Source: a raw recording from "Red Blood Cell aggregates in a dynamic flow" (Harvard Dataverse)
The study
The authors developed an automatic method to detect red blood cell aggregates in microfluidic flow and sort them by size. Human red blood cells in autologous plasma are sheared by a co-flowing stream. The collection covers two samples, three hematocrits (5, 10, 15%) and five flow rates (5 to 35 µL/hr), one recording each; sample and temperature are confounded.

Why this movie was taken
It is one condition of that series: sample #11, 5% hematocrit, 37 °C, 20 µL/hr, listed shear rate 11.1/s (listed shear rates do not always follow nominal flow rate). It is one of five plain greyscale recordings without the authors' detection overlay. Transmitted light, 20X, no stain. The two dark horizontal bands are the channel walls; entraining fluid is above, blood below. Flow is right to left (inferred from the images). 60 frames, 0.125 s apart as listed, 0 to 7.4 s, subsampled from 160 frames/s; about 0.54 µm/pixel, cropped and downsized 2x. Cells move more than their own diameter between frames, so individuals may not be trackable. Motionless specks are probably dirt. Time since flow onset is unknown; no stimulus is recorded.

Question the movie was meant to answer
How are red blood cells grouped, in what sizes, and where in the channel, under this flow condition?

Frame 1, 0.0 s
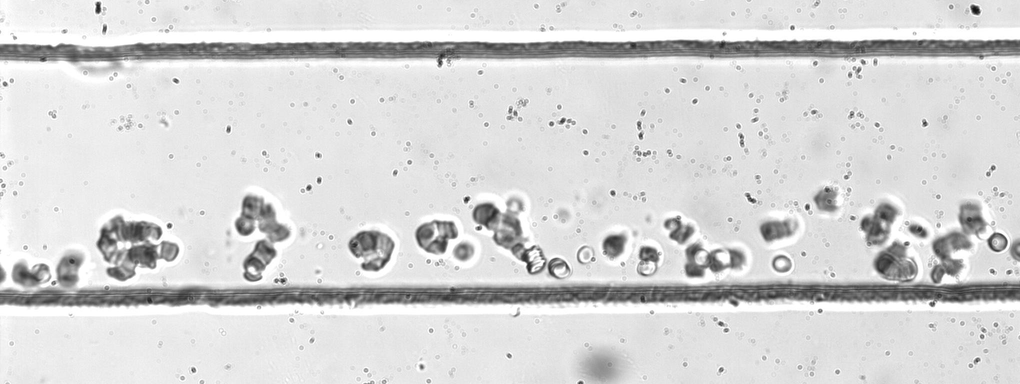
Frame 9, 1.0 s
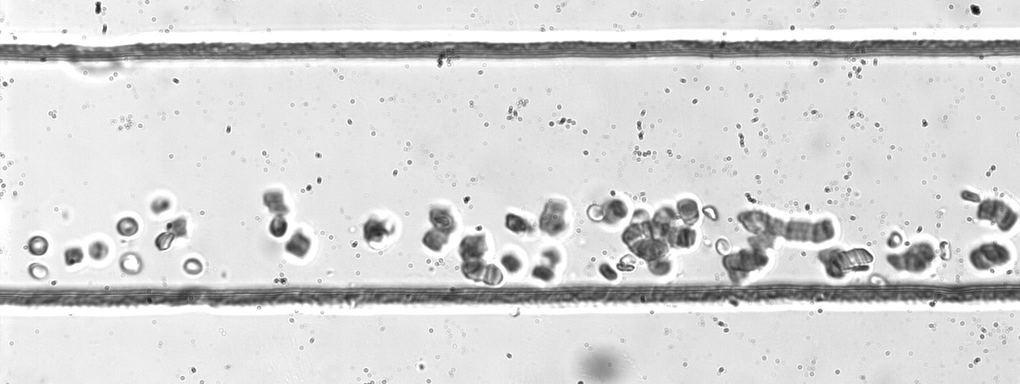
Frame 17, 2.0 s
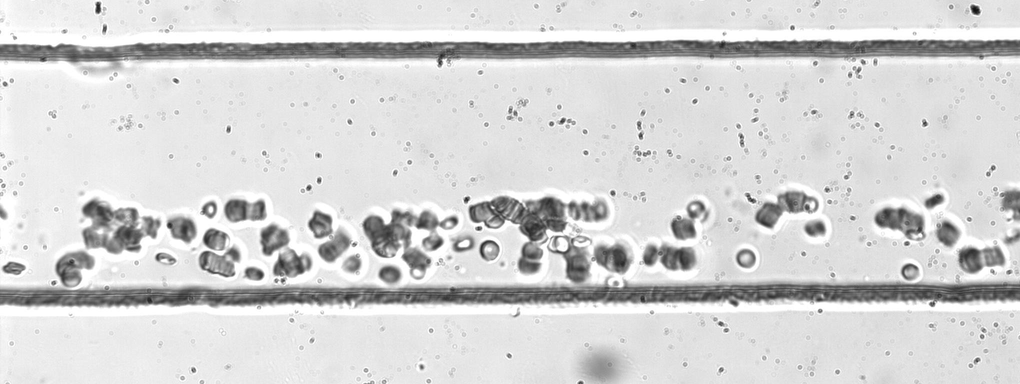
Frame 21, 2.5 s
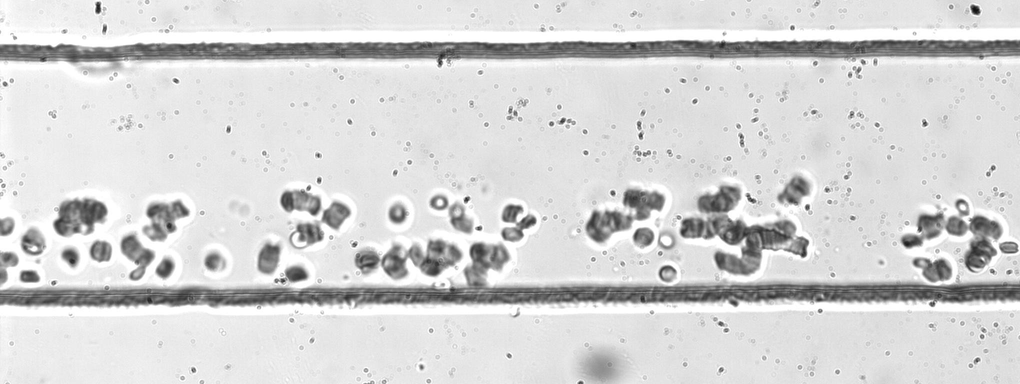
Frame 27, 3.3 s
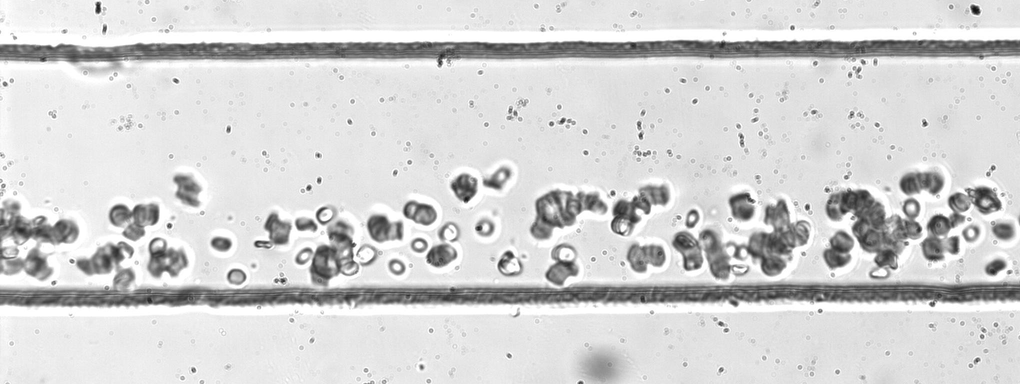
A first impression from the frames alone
Flow surges and relaxes within one nominally steady recording. Seen: focused inner cells move at about 0.6 mm/s at 1.4 s, about 1.0 mm/s at 4.0-4.4 s and about 0.7 mm/s near 7 s, while the cell layer widens (about 48 to 59 µm) and becomes more crowded near the peak. Speed and width rising together point to more blood inflow rather than a stronger entraining stream alone, which would be expected to squeeze the layer. Inference: pump pulsation, or viscosity and hematocrit changes feeding back on inflow, could cause it. The single listed 11.1/s then labels a range of shears, so each aggregate has its own shear history.

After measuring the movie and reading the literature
Blood flow surges during a supposedly steady recording
In a blood-flow recording treated as steady, most of the cell layer roughly doubles or triples its speed and then slows within seven seconds, and three of the four other plain recordings also clearly change speed, probably because of uneven pumping, which could not be tested.

What cannot be tested comes first: no pump record exists and the saline stream is almost unmarked, so the cause below is inferred.

Red cells in plasma enter a channel beside saline that drags and shears them. Aggregation depends on shear, and the group's companion paper states that steady flow was required and considered. In this movie it was not steady. I measured displacement in strips at fixed wall distance, separating sharp from blurred cells. Five of six combinations surged and relaxed; sharp cells went from 0.31 to 1.09 to 0.72 mm/s in the upper strip and from 0.33 to 0.63 to 0.46 near the wall. Forty of 42 window peaks beat mismatched frames at p < 0.01. The exception is the blurred cells nearest the wall, which began at 0.30, dipped to 0.16 and returned. A rouleau followed by eye at the peak moved at 1.0-1.1 mm/s. The proposed refutation, tracking cells at different depths, fails. Frame-by-frame matching was weak in the crowded middle, so the pooled values should be trusted, not single frames.

The blood layer thickened from 46 to 59 µm and barely thinned again; cell cover rose from 0.34 to 0.60.

Three of four other recordings are clearly unsteady: every strip changes, image halves agree (r 0.88-0.93), and two-step displacements match. Q35 is only suggestive. Speed and layer height rise together in two of five movies (main, Q5), oppose each other in two (Q7.5, Q10) and are unrelated in one. The reader's pairing is therefore not general.

A wider, faster layer does mean more blood. A duct calculation suggests the saline also rose about twofold (model only). At Q5 all heights change together, which constant pumping cannot give. Two feeds fluctuating unequally explain the whole set best, and such instability at low flow is documented, including for blood co-flow.

Could excerpting have produced it? Subsampling from 160 to 8 frames/s can alias fast displacements, but not at Q5-Q10, where steps are small. A wandering clock is ruled out at Q7.5, where upper and lower speeds peak at different times. Depth projection mixes slow and fast cells; sharp cells alone still surge. Background subtraction and cropping cannot change speed.

In-layer shear ranged over about 9-17 /s around the listed 11.1 (inferred). No effect on aggregate size was shown, and individual shear histories cannot be followed at 8 frames/s. This is an ordinary instrument effect and a caution for reuse of these recordings.

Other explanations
1. Depth mixing or mismatched cells (the reader's refuter): about 3%. Sharp cells surge in 3 of 3 bands and the all-cell map in 2 of 3; slow movies repeat it with unambiguous matching in 3 of 3. The non-surging near-wall blurred band is the one piece in its favour.

2. Irregular frame sampling or clock: about 3%. A clock change scales all bands equally and leaves layer height alone. In Q7.5 the upper/mid ratio goes about 0.62 -> 1.09 with peaks at 4.75 against 3.5-4.1 s. Tested in that one movie; the raw 160 frames/s file was not available.

3. Viscosity/hematocrit feedback at truly constant pump flow: about 7% as sole cause; as a contributor to the blood share about 25%, untested. At constant total flow the section-mean speed is fixed, but Q5 bands fall about 4-6.6x together.

4. Saline stream alone surging: about 7% here, since the layer widened; it remains possible for Q10 and Q7.5, where height and speed oppose each other (r -0.56 to -0.86).

5. Start-up transient or disturbance of tubing, not the pump itself: about 10%. Time since onset is unknown.

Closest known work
Nearest mechanism: PMC7281095 (opened, passages). Says syringe pumps cause fluidic instability at low flow rates in blood/reference co-flow and recommends an air cavity to damp it. Differs: imposes on-off flow, does not examine this dataset.

Nearest experiment: PMC6053157 (opened). Same group, 110 x 60 µm channel, Chemyx Nexus 3000 pump, 100 µL syringes, saline at 4x blood flow, sample #11. Differs: treats the flow as steady and gives time averages.

PMC7231304 (opened, passages): syringe-pump flow unstable at low rates from stepper-motor vibration; no blood.

PMC7142492 (opened, passages): blood/saline interface under imposed sinusoidal blood flow (periods 120-480 s); deliberate modulation.

PMC4545193 (group's JoVE protocol): tried, not available.

What is left as new: only the measurement that 4 of the 5 plain recordings opened from this dataset are unsteady on a scale of seconds.

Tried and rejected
- All-cell correlation alone: mixes depths and jumps between ridges; replaced by focus-separated maps with window pooling.
- Search range of 238 px clipped the sharp peak; widened to 320 px.
- Per-frame sharp matching in the main movie: too weak in the middle band (0 of 59 steps above the null).
- Q35 as a confirmed repeat: withdrawn. Upper bands dip at 2-3 s (0.69 -> 0.48 -> 0.70) but independent bands and image halves disagree.
- Saline speed from residual texture at Q20 and Q35: no usable signal.
- Q10 upper band at 0-5 s: very few, probably near-stationary objects; not used.
- Fixed-y shear in other movies: walls differ; redone relative to walls.
- Common period: not recoverable from 7.4 s.
- Speed-aggregate size link: inconsistent.
- One script returned no output and was rerun.

